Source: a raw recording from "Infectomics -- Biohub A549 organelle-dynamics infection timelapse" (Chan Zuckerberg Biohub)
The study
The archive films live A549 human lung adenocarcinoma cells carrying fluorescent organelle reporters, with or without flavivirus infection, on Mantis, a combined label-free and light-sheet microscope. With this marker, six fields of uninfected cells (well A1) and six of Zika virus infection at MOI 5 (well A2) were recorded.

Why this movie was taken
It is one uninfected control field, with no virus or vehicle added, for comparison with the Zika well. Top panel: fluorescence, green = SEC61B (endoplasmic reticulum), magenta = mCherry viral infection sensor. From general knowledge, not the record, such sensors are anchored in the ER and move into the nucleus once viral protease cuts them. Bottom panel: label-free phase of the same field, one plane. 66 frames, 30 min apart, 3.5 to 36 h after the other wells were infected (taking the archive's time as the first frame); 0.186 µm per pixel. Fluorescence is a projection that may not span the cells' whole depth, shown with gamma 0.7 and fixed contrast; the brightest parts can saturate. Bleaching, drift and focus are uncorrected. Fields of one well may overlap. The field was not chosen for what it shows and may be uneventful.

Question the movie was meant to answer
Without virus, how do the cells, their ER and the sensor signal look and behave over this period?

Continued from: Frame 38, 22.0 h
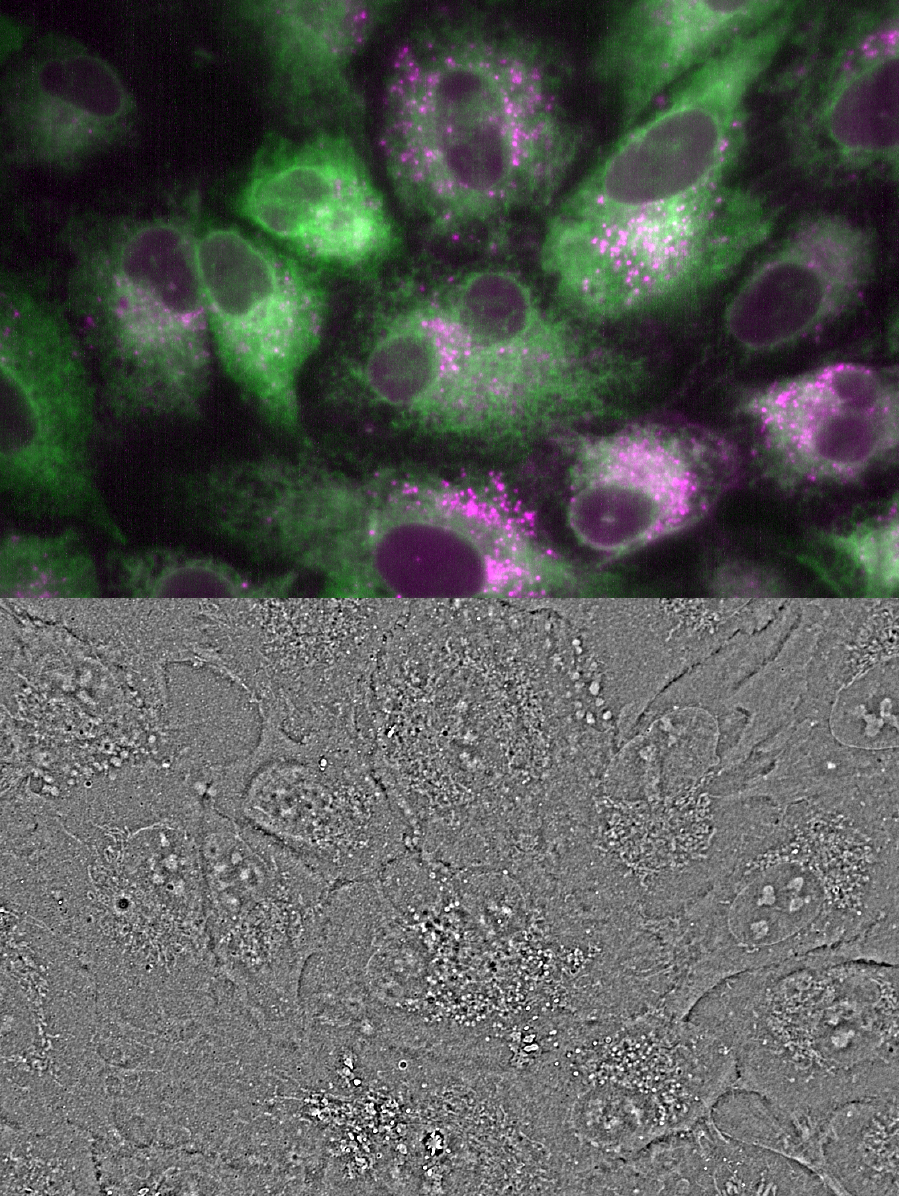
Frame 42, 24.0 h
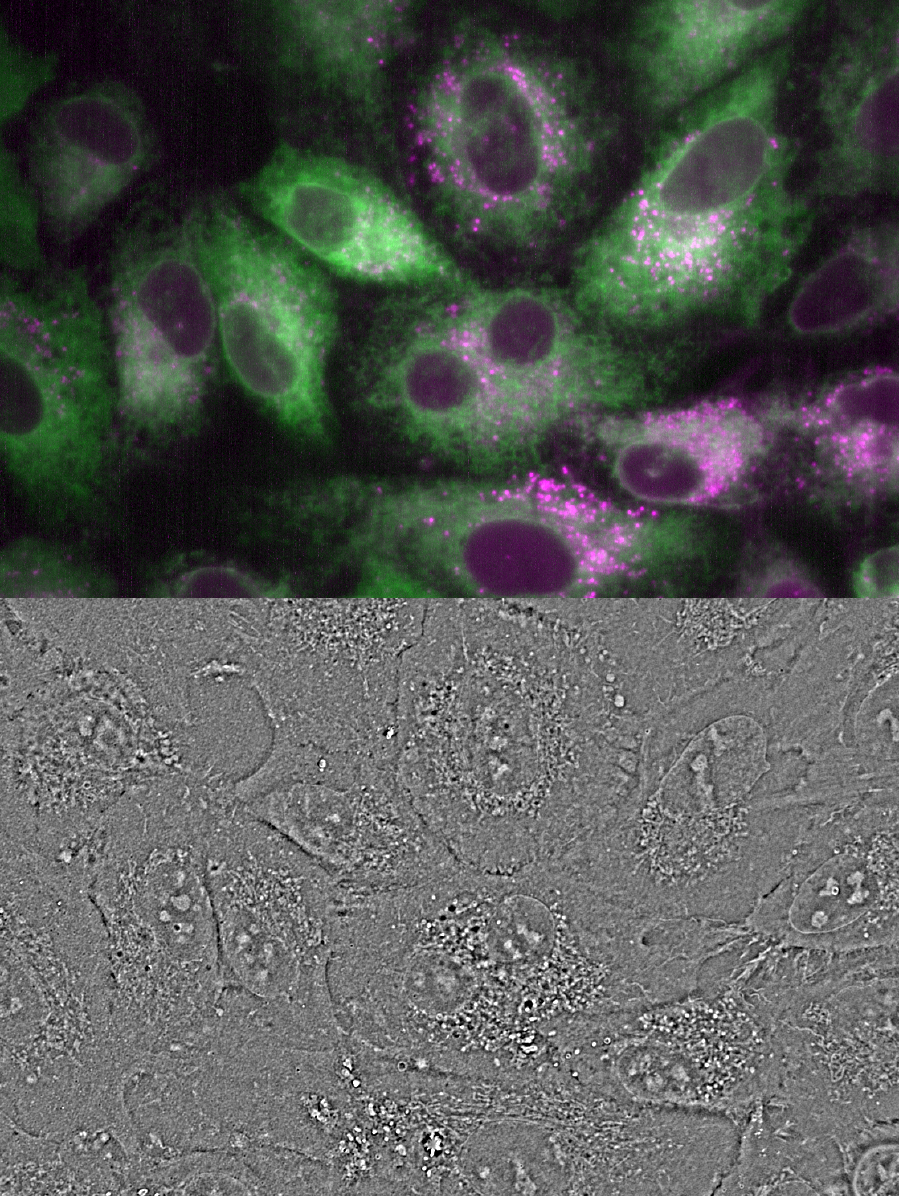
The large upper cell's nucleus resolves the ambiguity I left: its apparent lobes join into one elongated oval by 22.5 h and stay joined, with sensor puncta ringing it at 24.0 h. Transient indentation or overlying organelles now fit better than a separate small nucleus.

Several cells crawl in roughly the same direction while debris on the substrate stays put, so stage drift explains little of it. The cell below the binucleate one carries its nucleus about 17 µm, with many puncta ahead, while its puncta-rich neighbour moves upward and flattens into a wedge. To the left, one compact bright cell stretches into a spindle, its ER drawn toward the central junction; another slides its nucleus into its former ER-filled tail, probably through cytoskeletal repositioning.

The binucleate cell keeps both nuclei, but its puncta cluster loosens between them, suggesting reversible transport. Several nuclei look richer in sensor mainly as SEC61B haze falls, with no clear nuclear entry.

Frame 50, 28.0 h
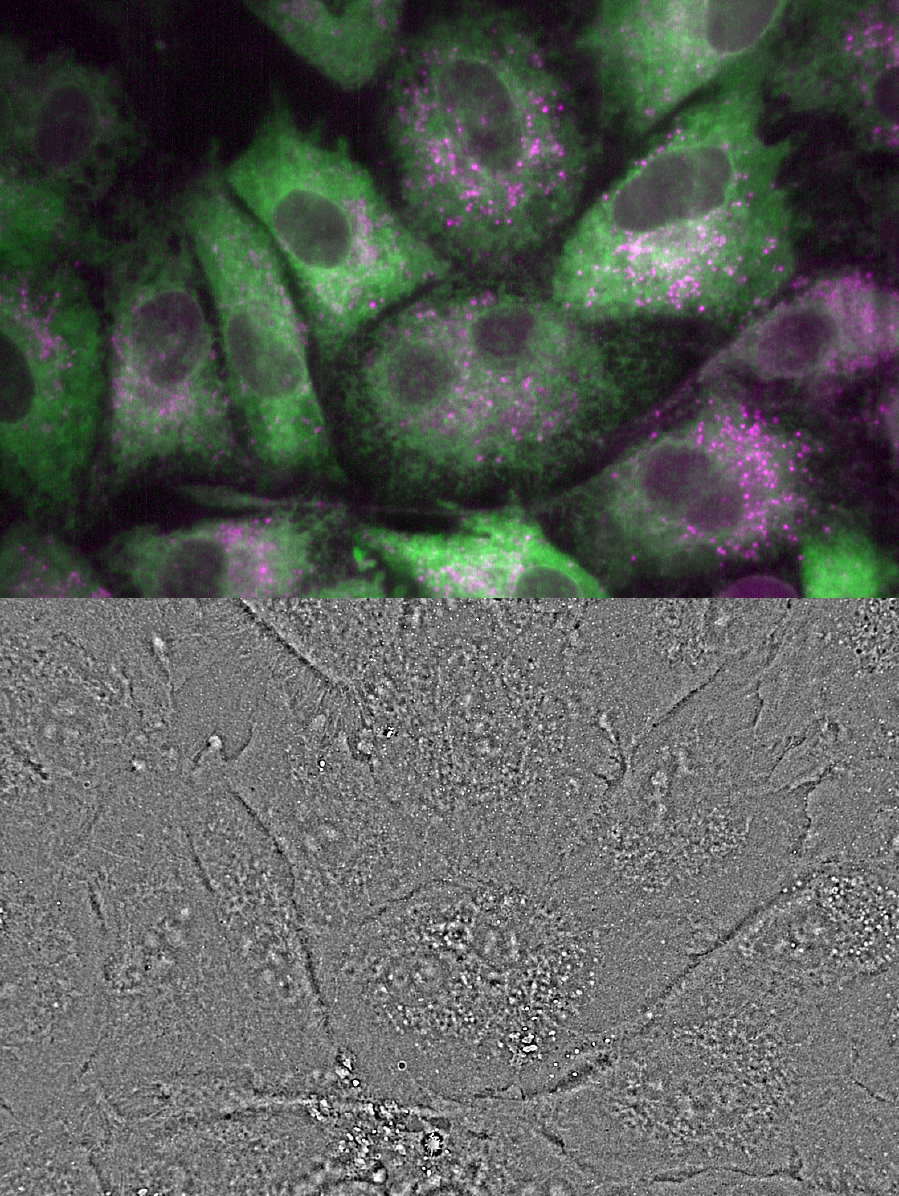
The two puncta-rich cells beside the binucleate cell migrate in the same direction, clearing space that others fill. The lower cell carries its nucleus roughly 30 µm toward the right edge. Its long rear tail narrows by 26.0 h and is mostly withdrawn by 27.5 h, leaving faint strands; adhesion release and rear contraction probably drive this. Its upper neighbour becomes a spindle, then trails a thin process along the binucleate cell's border. In both, sensor puncta lie mainly ahead of the nucleus, again matching front-rear polarity.

A bright cell enters the vacated space from below, its ER reaching into pointed protrusions. The binucleate cell spreads a broad lacy ER margin, bounded by smooth phase edges, while its puncta disperse. To its left, one bright cell elongates and its neighbour broadens.

Nuclei now look less sensor-rich as SEC61B haze returns after a focus failure at 25.5 h. This supports focus, rather than cleavage, as the cause of their earlier apparent enrichment.

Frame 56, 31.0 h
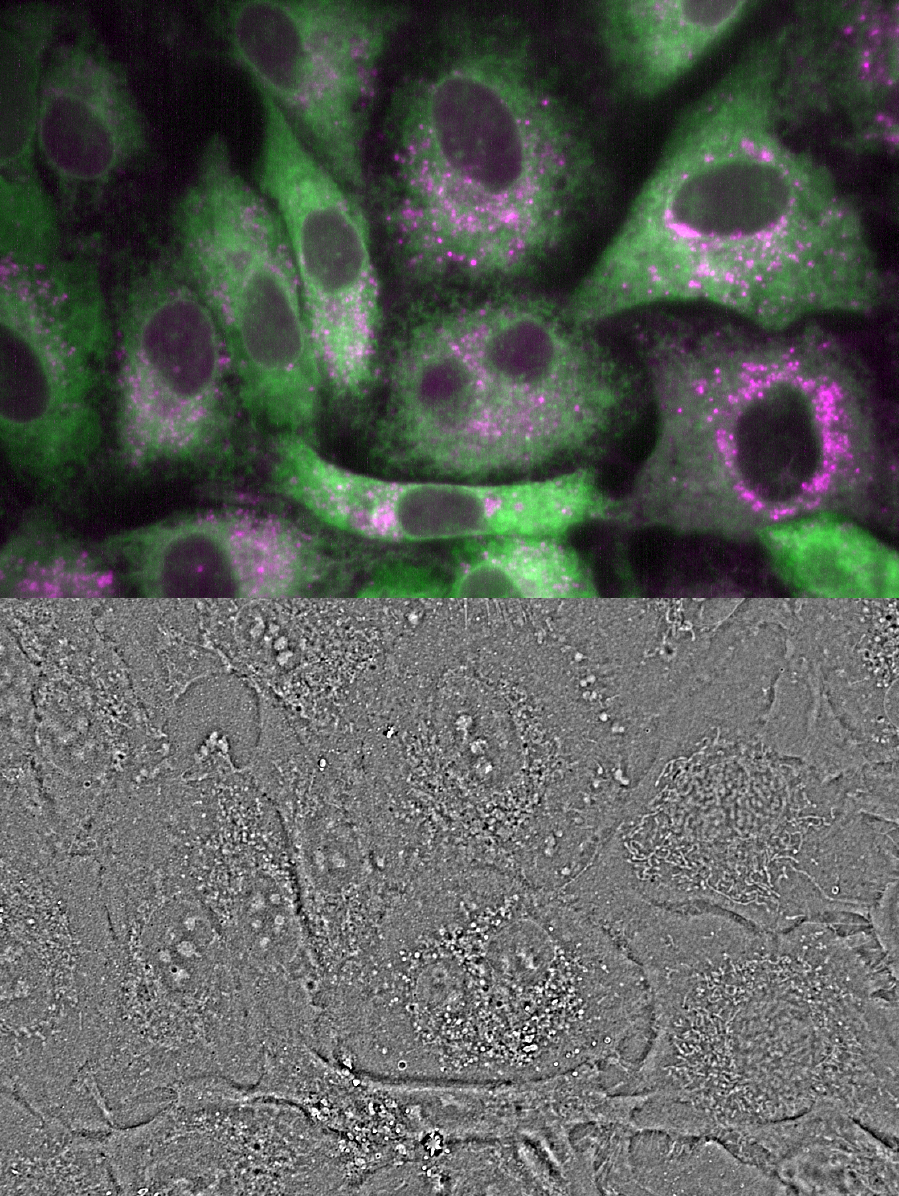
The two right-hand cells gather their sensor puncta tightly around the nucleus, abruptly in the last half hour, and their diffuse nuclear sensor falls at the same moment. In the lower, puncta-rich cell it drops to about a third between 30.5 and 31.0 h, although SEC61B over that nucleus stays low throughout. The earlier haze was therefore mostly a soluble pool inside the nucleus, not out-of-focus light, and this uninfected cell had nuclear sensor without viral protease. In HeLa cells, plain mCherry also reaches nuclei (PMC13399571). Phase shows no clear nucleoli in either cell, so late prophase, with the pool escaping as the envelope opens, is the likeliest reading. The upper cell's creased nucleus shows fine SEC61B lines at 30.0 h, probably envelope folds, before smoothing.

The lower cell spreads upward as its former puncta-rich neighbour leaves the field, while the binucleate cell withdraws its broad margin on that side. The bright newcomer moves its nucleus roughly 25 µm and stretches into a bar beneath the binucleate cell, probably guided by neighbouring borders, with puncta on both sides of its nucleus. To the left, another bright cell narrows into a spindle, its ER and puncta massed toward the binucleate cell.

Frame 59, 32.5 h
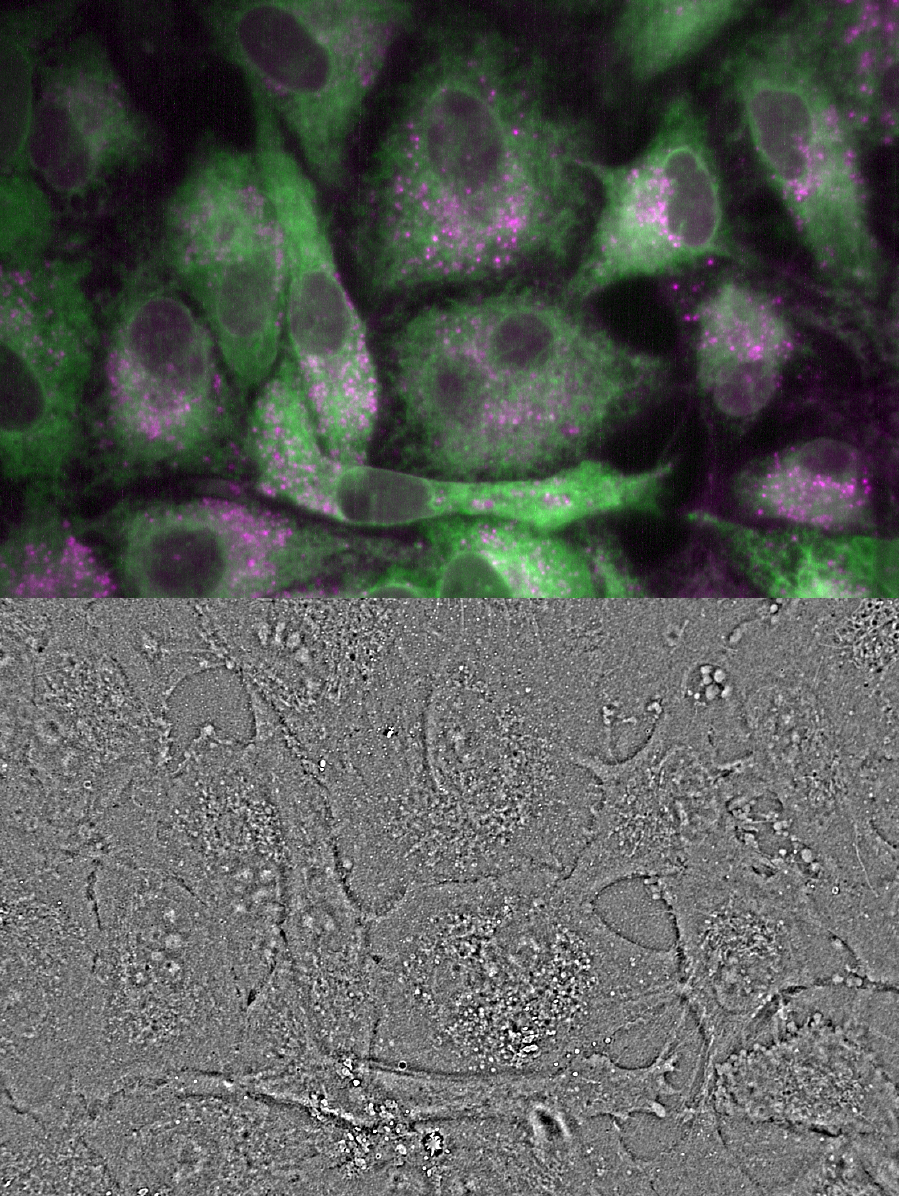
Both right-hand cells divide almost together, confirming the mitotic entry suggested by their puncta rings and lost nucleoli at 31.0 h. By 31.5 h the lower cell is fully rounded, and the upper has contracted, still tethered by retraction fibres. Its sensor puncta are clumped and its ER is pushed around an ER-poor centre, probably spindle and chromosomes. By 32.0 h four small cells replace them, with blebbing edges on the lower pair, fitting a contractile cortex after cytokinesis. By 32.5 h SEC61B rims new nuclei and the daughters are spreading, the upper pair faster. Puncta pass to all four and gather beside the nuclei. The lower daughters' nuclei again hold diffuse sensor, close to their mother's level before division, so soluble sensor probably re-enters, or is trapped, as envelopes re-form; overlying signal may add a little.

As the dividing cells withdraw, the binucleate cell pushes a pointed ER margin into the gap. The bar-shaped cell moves its nucleus away from them, its puncta-rich end bending upward.

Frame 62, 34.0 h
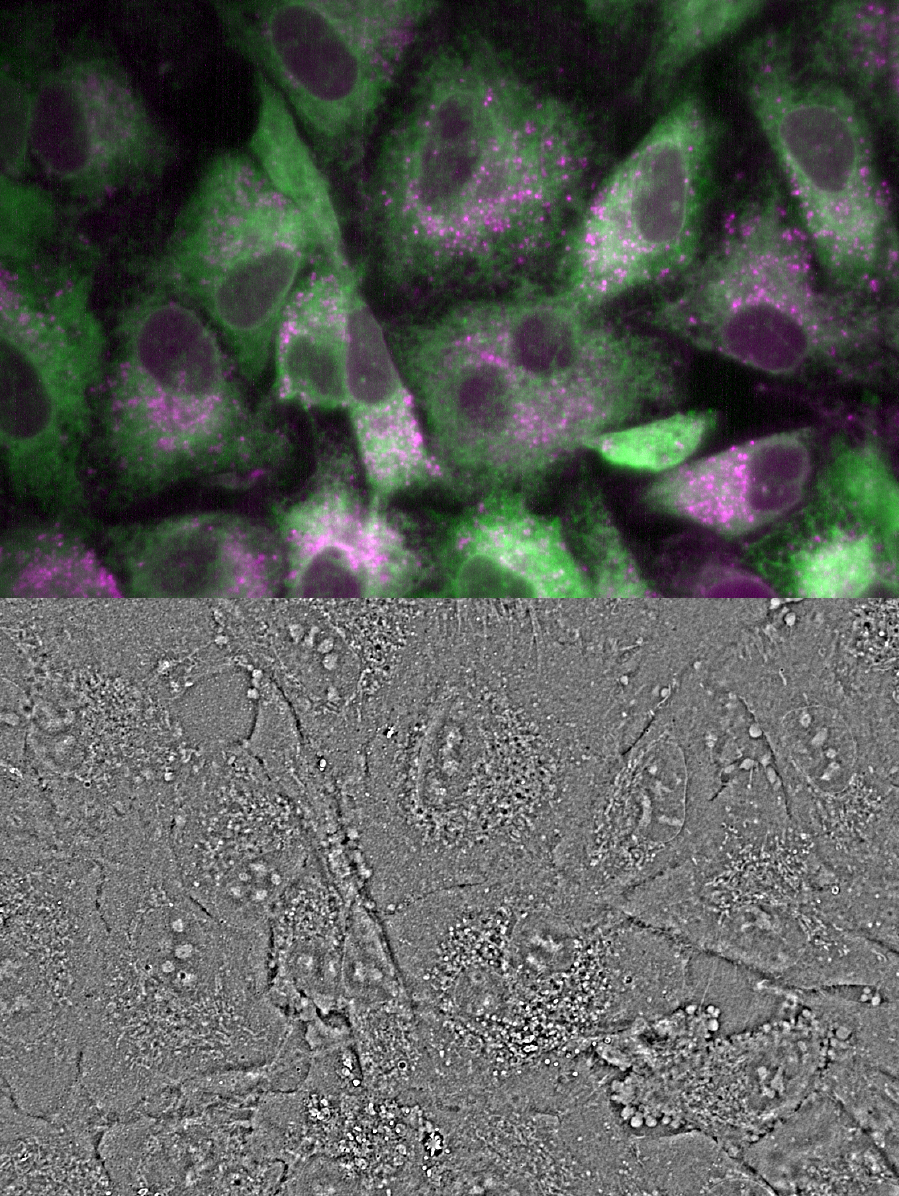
The bar-shaped cell appears to pull itself in two, leaving a piece of cytoplasm without a visible nucleus. Its nucleus travels roughly 25 µm toward the upturned, puncta-rich end, while the opposite arm thins to a strand by 33.5 h and is an isolated, ER-bright sliver with few puncta by 34.0 h. Migration-driven fragmentation, with the main body contracting while the arm stays adhered, is my best guess; a tether too thin to see could remain. Phase-bright blebs border the sliver and the adjoining daughter, so I cannot assign them to either.

The neighbouring bright spindle slides down along the binucleate cell, its nucleus becoming angular behind its puncta, while a puncta-rich cell moves up into the vacated strip.

The mitotic daughters continue into interphase: they spread and nucleoli are distinct, at least in the upper pair. The lower pair's nuclei enlarge, probably through chromatin decondensation and flattening. Their faint nuclear sensor haze persists without a clear rise, so it still cannot be read as cleavage.

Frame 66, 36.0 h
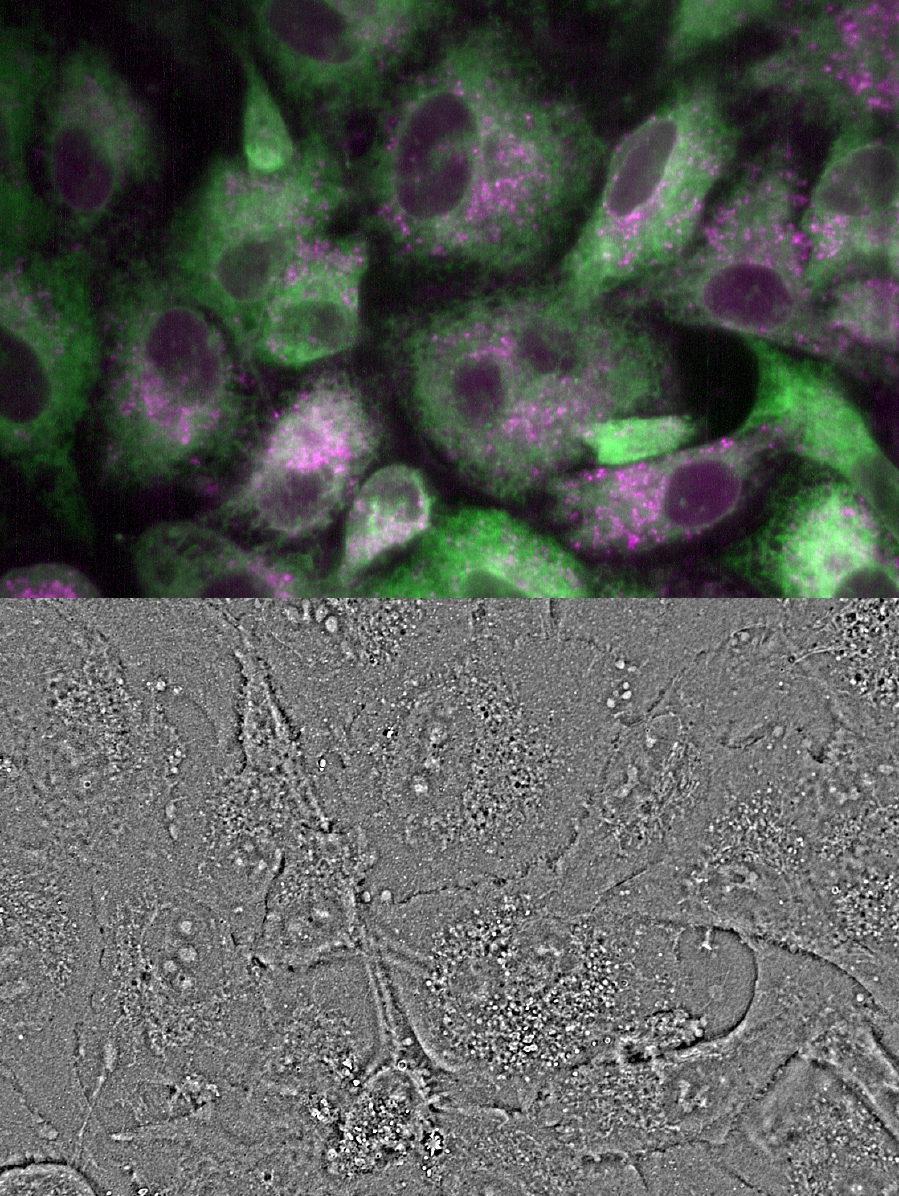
The bright spindle releases its hold between its neighbours, contracts, and appears to leave its own rear behind. At 34.0 h a long ER-bright tail still runs up from its nucleus; by 34.5 h that tail is separate, and by 35.0 h it has shortened into a teardrop with no visible nucleus. The spindle is therefore its likely parent, a second probable migration-torn fragment. The nucleus slides about 19 µm down along the binucleate cell by 35.0 h, becomes triangular, then by 36.0 h occupies a compact pear-shaped cell that still has a SEC61B-lined nucleus. Phase strands running back along its path are probably retraction fibres, so a fine tether is possible; rounding for mitosis or detachment also remains possible.

The first sliver stays isolated for two more hours, which strengthens the fragmentation reading, and its parent survives as a small nucleated cell pressed against the cell to its left. Remaining phase granules lie mainly along the sliver while the adjoining daughter smooths and spreads, so that daughter's cortex is probably settling. A bright cell entering from the right borders the remaining gap with a smooth concave edge, as expected of contractile actin between adhesions.

The binucleate cell keeps both nuclei. Its nuclear sensor and that of the lower mitotic daughters stay level to the last frame, so faint nuclear sensor remains part of this uninfected baseline.

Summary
These A549 cells migrate, reshape and divide while keeping a continuous ER: SEC61B marks thick membrane around each nucleus and a thinning peripheral network. From 3.5 to 8 h, spreading and crawling cells close much of the bare substrate. Later they repeatedly exchange neighbours, extending ER into protrusions and withdrawing it from retracting tails, probably through microtubule guidance, adhesion turnover and actomyosin contraction. Sensor puncta often, but not always, lie ahead of the moving nucleus.

One cell rounds and divides at 17–18.5 h, and another probably divides at 19–20 h. Two neighbours divide almost together at 31–32.5 h. ER surrounds an ER-poor centre during rounding, then rims the daughter nuclei, and puncta pass to the daughters. A binucleate cell, well supported from 6.5 h, keeps both nuclei to 36 h without dividing. Around 33–34.5 h two migrating cells apparently each leave a cytoplasmic fragment. Uninfected nuclei hold a low, variable amount of diffuse sensor.

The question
The movie answers it largely. Without virus, the cells stay adherent, motile and able to divide, with no clear death or lasting ER collapse (8.0, 13.5, 24.0, 36.0 h). Mitotic ER remodelling resolves within hours (17.5–22, 31–34 h). The brightest sensor signal is in cytoplasmic puncta throughout.

With background removed, nuclear sensor is level in the binucleate cell (about 0.14 of full scale, 6.5–36 h) and declines overall in the large upper cell. In one puncta-rich cell it more than doubles between 10 and 21 h (0.05 to 0.13), but its cytosol rises at least as much, so accumulation fits better than cleavage. That nuclear signal falls to a third at mitotic entry (30.5–31 h), showing a soluble nuclear pool without viral protease. Much of the apparent enrichment around 24 h is SEC61B haze falling with focus, and shared sensor-background steps at 9.5 and 18.5 h also mislead the eye. In one Zika field, sampled responding nuclei reach about 0.4–0.85 from 22 h, well above the roughly 0.2 ceiling of the nuclei tracked here.

Bleaching is uncorrected, only a few nuclei were followed, and one field gives no division rate or well-wide baseline.

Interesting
1. Sensor puncta look unlike ER, and at 8.0 h sensor rings a phase-dark round body. ER turnover might deliver mCherry, which keeps fluorescing in lysosomes (PMC3931630), and freed mCherry might feed the nuclear pool; in HeLa cells autolysosomes contribute to nuclear mCherry (PMC13399571). I am moderately confident of an endolysosomal identity, much less of that route. Test with LAMP1 or LysoTracker, bafilomycin, ATG7 or FAM134B loss, and a blot for cleaved sensor.

2. Nuclei become notched beside organelle clusters and recover within hours (7–8, 9–9.5, 11–11.5 h). Crowding around the centrosome may press into a compliant envelope. The reversibility is fairly certain, but the cause is not, since rotation or tilt could contribute. Test with lamin and centrosome markers in 3D, plus nocodazole or dynein inhibition.

3. An ER-bright sliver with few puncta and no visible nucleus stays isolated from 34 to 36 h, and the spindle cell's tail separates by 34.5 h and becomes a similar teardrop. Migration may tear off cytoplasm. I am moderately confident for both, though fine tethers could remain. Test with membrane and DNA labels, faster 3D imaging and myosin inhibition, then follow each fragment's survival or uptake.

